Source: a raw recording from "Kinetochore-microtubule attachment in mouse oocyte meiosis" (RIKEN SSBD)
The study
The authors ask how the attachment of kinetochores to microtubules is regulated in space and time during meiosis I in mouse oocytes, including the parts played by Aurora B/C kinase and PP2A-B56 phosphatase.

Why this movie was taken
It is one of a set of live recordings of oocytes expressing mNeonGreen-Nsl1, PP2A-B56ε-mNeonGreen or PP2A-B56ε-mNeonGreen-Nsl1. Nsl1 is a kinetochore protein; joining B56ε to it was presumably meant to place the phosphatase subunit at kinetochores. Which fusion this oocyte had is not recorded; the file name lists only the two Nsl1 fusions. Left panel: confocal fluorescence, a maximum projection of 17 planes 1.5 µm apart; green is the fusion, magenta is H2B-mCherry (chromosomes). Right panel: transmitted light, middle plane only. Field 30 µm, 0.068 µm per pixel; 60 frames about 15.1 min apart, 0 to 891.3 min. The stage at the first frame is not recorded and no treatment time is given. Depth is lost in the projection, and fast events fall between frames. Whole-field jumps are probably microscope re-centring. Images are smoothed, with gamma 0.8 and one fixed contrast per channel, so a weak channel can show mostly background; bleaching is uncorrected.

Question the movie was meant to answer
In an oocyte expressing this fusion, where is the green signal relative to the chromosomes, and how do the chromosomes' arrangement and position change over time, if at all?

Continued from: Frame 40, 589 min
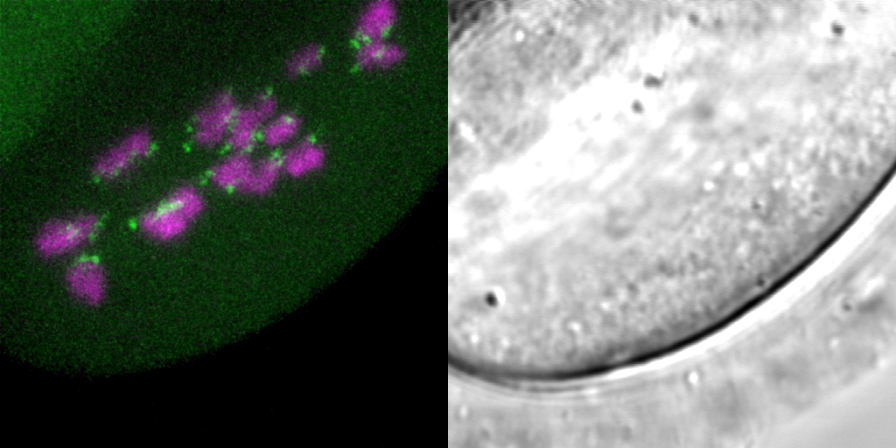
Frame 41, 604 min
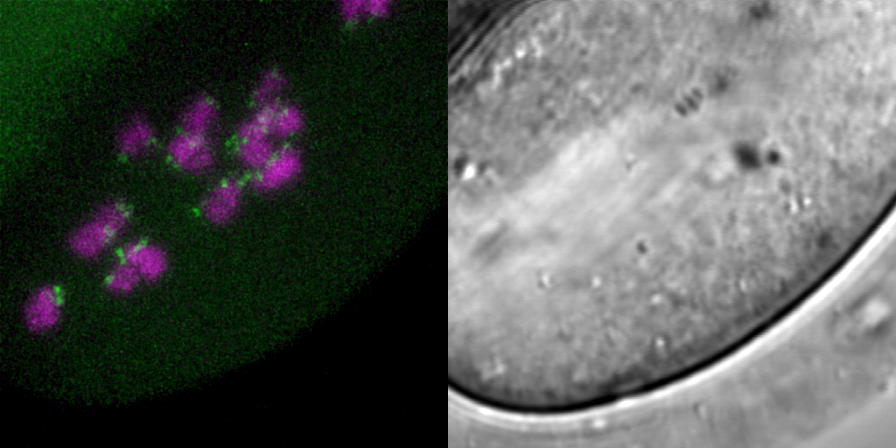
The chromosomes are regrouping along the streaked zone without congressing, so this set stays in a prometaphase II-like state about nine and a quarter to nine and three-quarter hours after envelope breakdown. The central cluster has opened into smaller clumps with chromosome-free gaps, and the set now spans a little over 30 µm, with the far pair cut off by the field edge.

The granule-poor streaks lie partly between chromosomes, with bodies on both sides. Many dyads near them, including the outermost one in view, turn their Nsl1-fusion foci inward and their arms away. This strengthens the idea that kinetochores engage the surface of a long microtubule array, although a midplane image cannot be matched exactly to a projection.

Most bodies look rounder, and none is clearly stretched between end foci, so sustained biorientation is not evident. Rotation could hide some stretching. The foci look dimmer mainly because the whole field was brighter at 589 min; they are about as bright as at 574 min, so no loss of the fusion from kinetochores is indicated.

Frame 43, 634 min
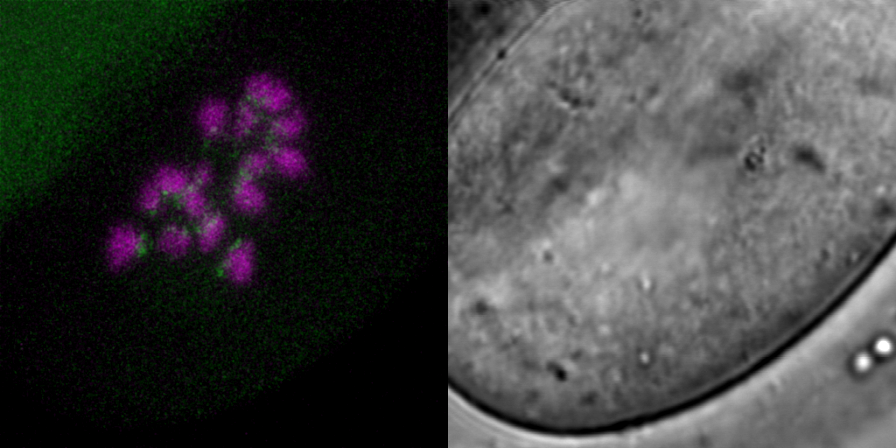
The dispersed chromosomes have drawn back together about ten hours after envelope breakdown, yet this set remains in a prometaphase II-like state without a plate. Its long-axis span falls from a little over 30 µm to roughly 17 µm, mostly by 619 min, while the nearby cortex shifts little. The far pair has left the field edge and probably rejoined the upper group. The granule-poor zone also looks shorter, with fainter streaks, so a long microtubule array may be shortening. The array tilting out of the imaging plane would look similar, because the projection loses depth.

By 634 min two loose groups surround a partly chromosome-free centre. Several outer dyads still point Nsl1-fusion foci inward, supporting continued engagement with a central array rather than sister separation.

Diffuse fusion signal has fallen sharply in this compartment, and its kinetochore foci are dimmer. The whole field dims somewhat between 619 and 634 min, but the neighbour stays as bright as at 574 min, so neither that nor uniform bleaching explains the difference. Probably the cytoplasms are now separate and this one is losing fusion, as a polar body might, although depth could contribute.

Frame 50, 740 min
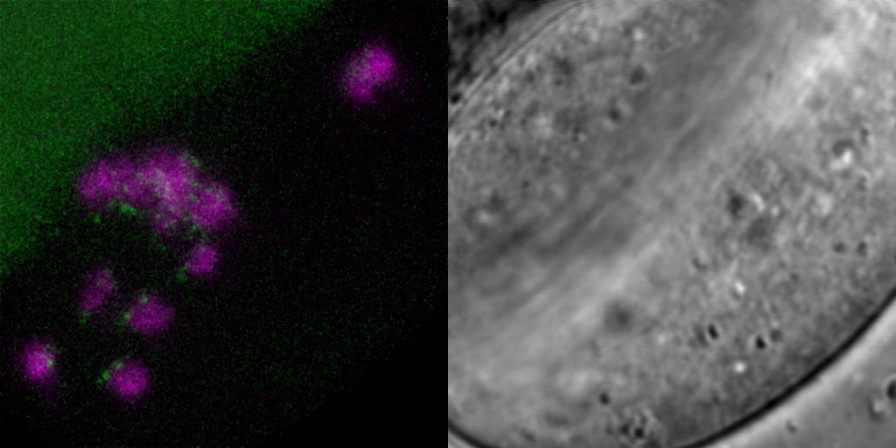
The chromosomes in this compartment are regrouping unevenly around a re-extending microtubule array, leaving the set in a prometaphase II-like state nearly twelve hours after envelope breakdown. By 665 min they open into a curved main group and a scattered set around a clearer centre, with one body far out along the axis. The main group packs into a bar about 11 µm long by 680 min, loosens into clumps at 695 and 710 min, and by 740 min is a crescent of similar length near the neighbouring compartment, while several dyads stay scattered beyond a gap.

Nsl1-fusion foci on the crescent's inner edge and on many scattered dyads face that gap, with arms outward. This strengthens the view that kinetochores engage the surface of a central array, and it argues against anaphase, as does the repeated packing and loosening. Long parallel streaks, clear again from about 695 min, cross the field by 740 min, so the shortening suggested at 634 min was reversible or partly tilt. One body again lies far along them, and the set spans a little over 30 µm.

An overlong spindle with poor congression is probable, but microtubules are unlabelled, and the fusion remains unidentified.

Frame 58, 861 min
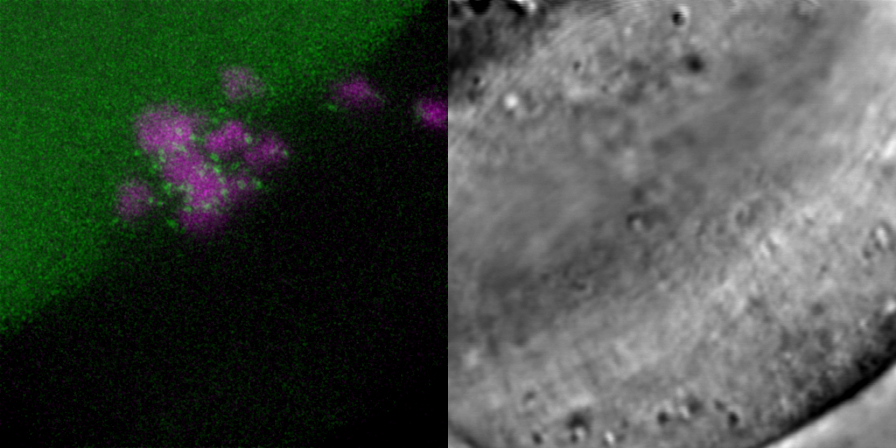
The chromosomes briefly come close to a metaphase II plate and then lose it, leaving the set in a prometaphase II-like state nearly fourteen hours after envelope breakdown. The scattered dyads mostly join the crescent by 786 min, and at 801 min the main group is a curved band about 11 µm by 5 µm, lying across the streaked axis. Nsl1-fusion foci along parts of both flanks suggest that some sister kinetochores face opposite poles. Congression was therefore delayed, not absent.

The band loosens by 816 min and is a ragged cluster by 861 min. Three bodies lie far along the axis at 755 min; one heads back by 770 min and is no longer separate by 786 min, while two stay out, probably still near one pole. A body at the opposite end lies farther out at 816 min, and one is again beside the cluster at 846 min. Unstable or uncorrected attachments on an overlong spindle could explain this. No two separating sets indicate anaphase.

The neighbour's diffuse signal now overlaps the chromosomes, probably through projection. Foci are again distinct, so some earlier dimming was probably depth; kinetochores retain the fusion despite the dark cytoplasm.

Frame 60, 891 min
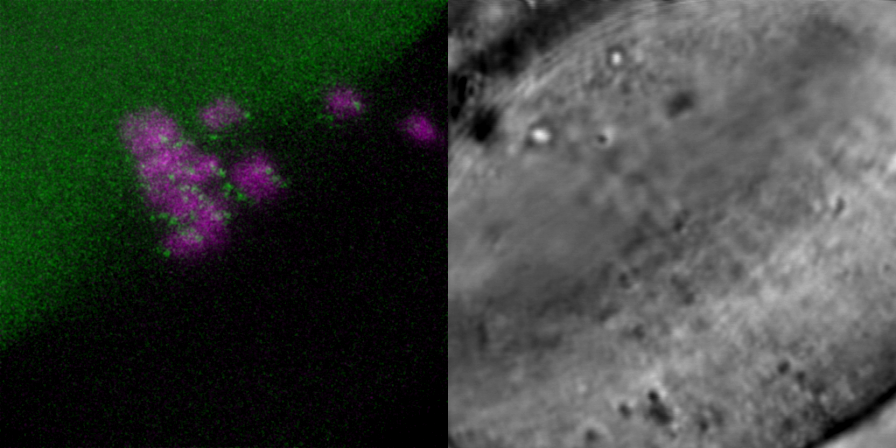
The chromosomes are congressing again, so this set ends the movie in late prometaphase II, a little over fourteen hours after envelope breakdown. The separate dyad on the far side of the cluster has joined it, or lies over it in projection, by 876 min, while other bodies project along the streaked axis. By 891 min most chromosomes form a ragged band about 11 µm by 5 µm across that axis. The loss of alignment at 861 min was therefore reversible.

One body stays just beside the band and another a little apart, while two remain about 12 and 17 µm away along the axis, barely changed. This uneven recovery fits unstable attachments in the main group and persistent polar attachment of the outliers, though neither is measured. Nsl1-fusion foci crowd the outlier-facing flank and overlie chromatin, with fewer opposite, so sister biorientation is not established.

No anaphase II begins, which suits metaphase II arrest or a stalled polar-body spindle. The fusion stays at kinetochores but remains unidentified.

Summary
This oocyte completed meiosis I from the germinal-vesicle stage, then one chromosome set behaved as in prometaphase II. The germinal vesicle became permeable to the diffuse fusion by 30 min and had lost its outline by 45 min, and chromatin around the nucleolus condensed into bivalents, ringed by 121 min. From 181 min the bivalents stretched along a shared axis with Nsl1-fusion foci at both tips, as expected when opposite spindle poles pull on homologous kinetochores. They congressed slowly, with repeated excursions (242–393 min), and packed into a stepped band. Homologues separated between 423 and 438 min, presumably through separase cleavage of arm cohesin, with kinetochores mostly leading. A cleft was forming by about 453 min and divided the cell by about 483 min.

The set filmed from 499 min probably lies in the first polar body, and is probably the sister of the set seen at 453 min, although field jumps broke continuity. It stayed condensed, opened into dyads by 574 min and spread over about 30 µm along a streaked zone, probably a spindle. It approached a plate at 801 min, loosened by 861 min and was regrouping at 891 min. No anaphase II occurred.

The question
The movie answers this partly. Localisation is clear: the fusion marks probable centromere clusters on prophase chromatin (0 min), opposite tips of bivalents (181–363 min; 242 min is a good example), mainly the poleward face of separated homologues (438 and 453 min), and kinetochore ends of dyads (574–891 min). A diffuse pool is dimmer over the nucleus than the cytoplasm before envelope breakdown. During meiosis I its displayed signal around the chromosomes falls by about half while the kinetochore foci brighten, by recruitment, bleaching of the free pool, or both. Late in the movie it is strongest in the neighbouring compartment.

Arrangement is clear in meiosis I: ring, staggered column, stepped band, then two sets. Afterwards one set packs, disperses, nearly aligns and loosens again. Position changes slowly before anaphase: the chromosomes' centre goes from about 21 to 14 µm from the nearest visible oocyte margin between 242 and 423 min. That fits spindle migration, but rotation or a focal shift could contribute, and the oocyte's own set later leaves view. Which fusion was expressed, and whether it alters attachment, cannot be judged without a matched control.

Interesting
1. The two compartments diverge in diffuse fusion. They match at 529 min; the neighbour then roughly doubles by 619 min, while the filmed compartment holds until about 604 min, drops sharply by 634 min and is nearly dark at 891 min, with kinetochore foci kept. Another oocyte of this set behaves alike: its oocyte compartment brightens as its polar body darkens. Continued translation in the oocyte, with leakage or degradation in the polar body and slow kinetochore turnover, could explain this. The difference is secure, its cause is not. A membrane-integrity dye, a translation inhibitor and photobleaching of foci would test it.

2. Dyads spread along the streaked zone with kinetochores inward and arms outward (574–604 and 740 min). Lateral attachment to an overlong spindle could produce this. I am moderately confident of the geometry, less of the cause. Labelled tubulin, cold-stable microtubule staining and more frequent imaging would test it.

3. Bivalents reached near-alignment at 363 min, loosened by 393 min, and entered anaphase by 438 min from an imperfect band. Attachment correction may continue until late, with a permissive checkpoint. The excursions are clear, the mechanism is a guess. Tracking kinetochores with Mad2, with and without Aurora B/C inhibition, in Nsl1-only and B56ε-Nsl1 oocytes would test it.

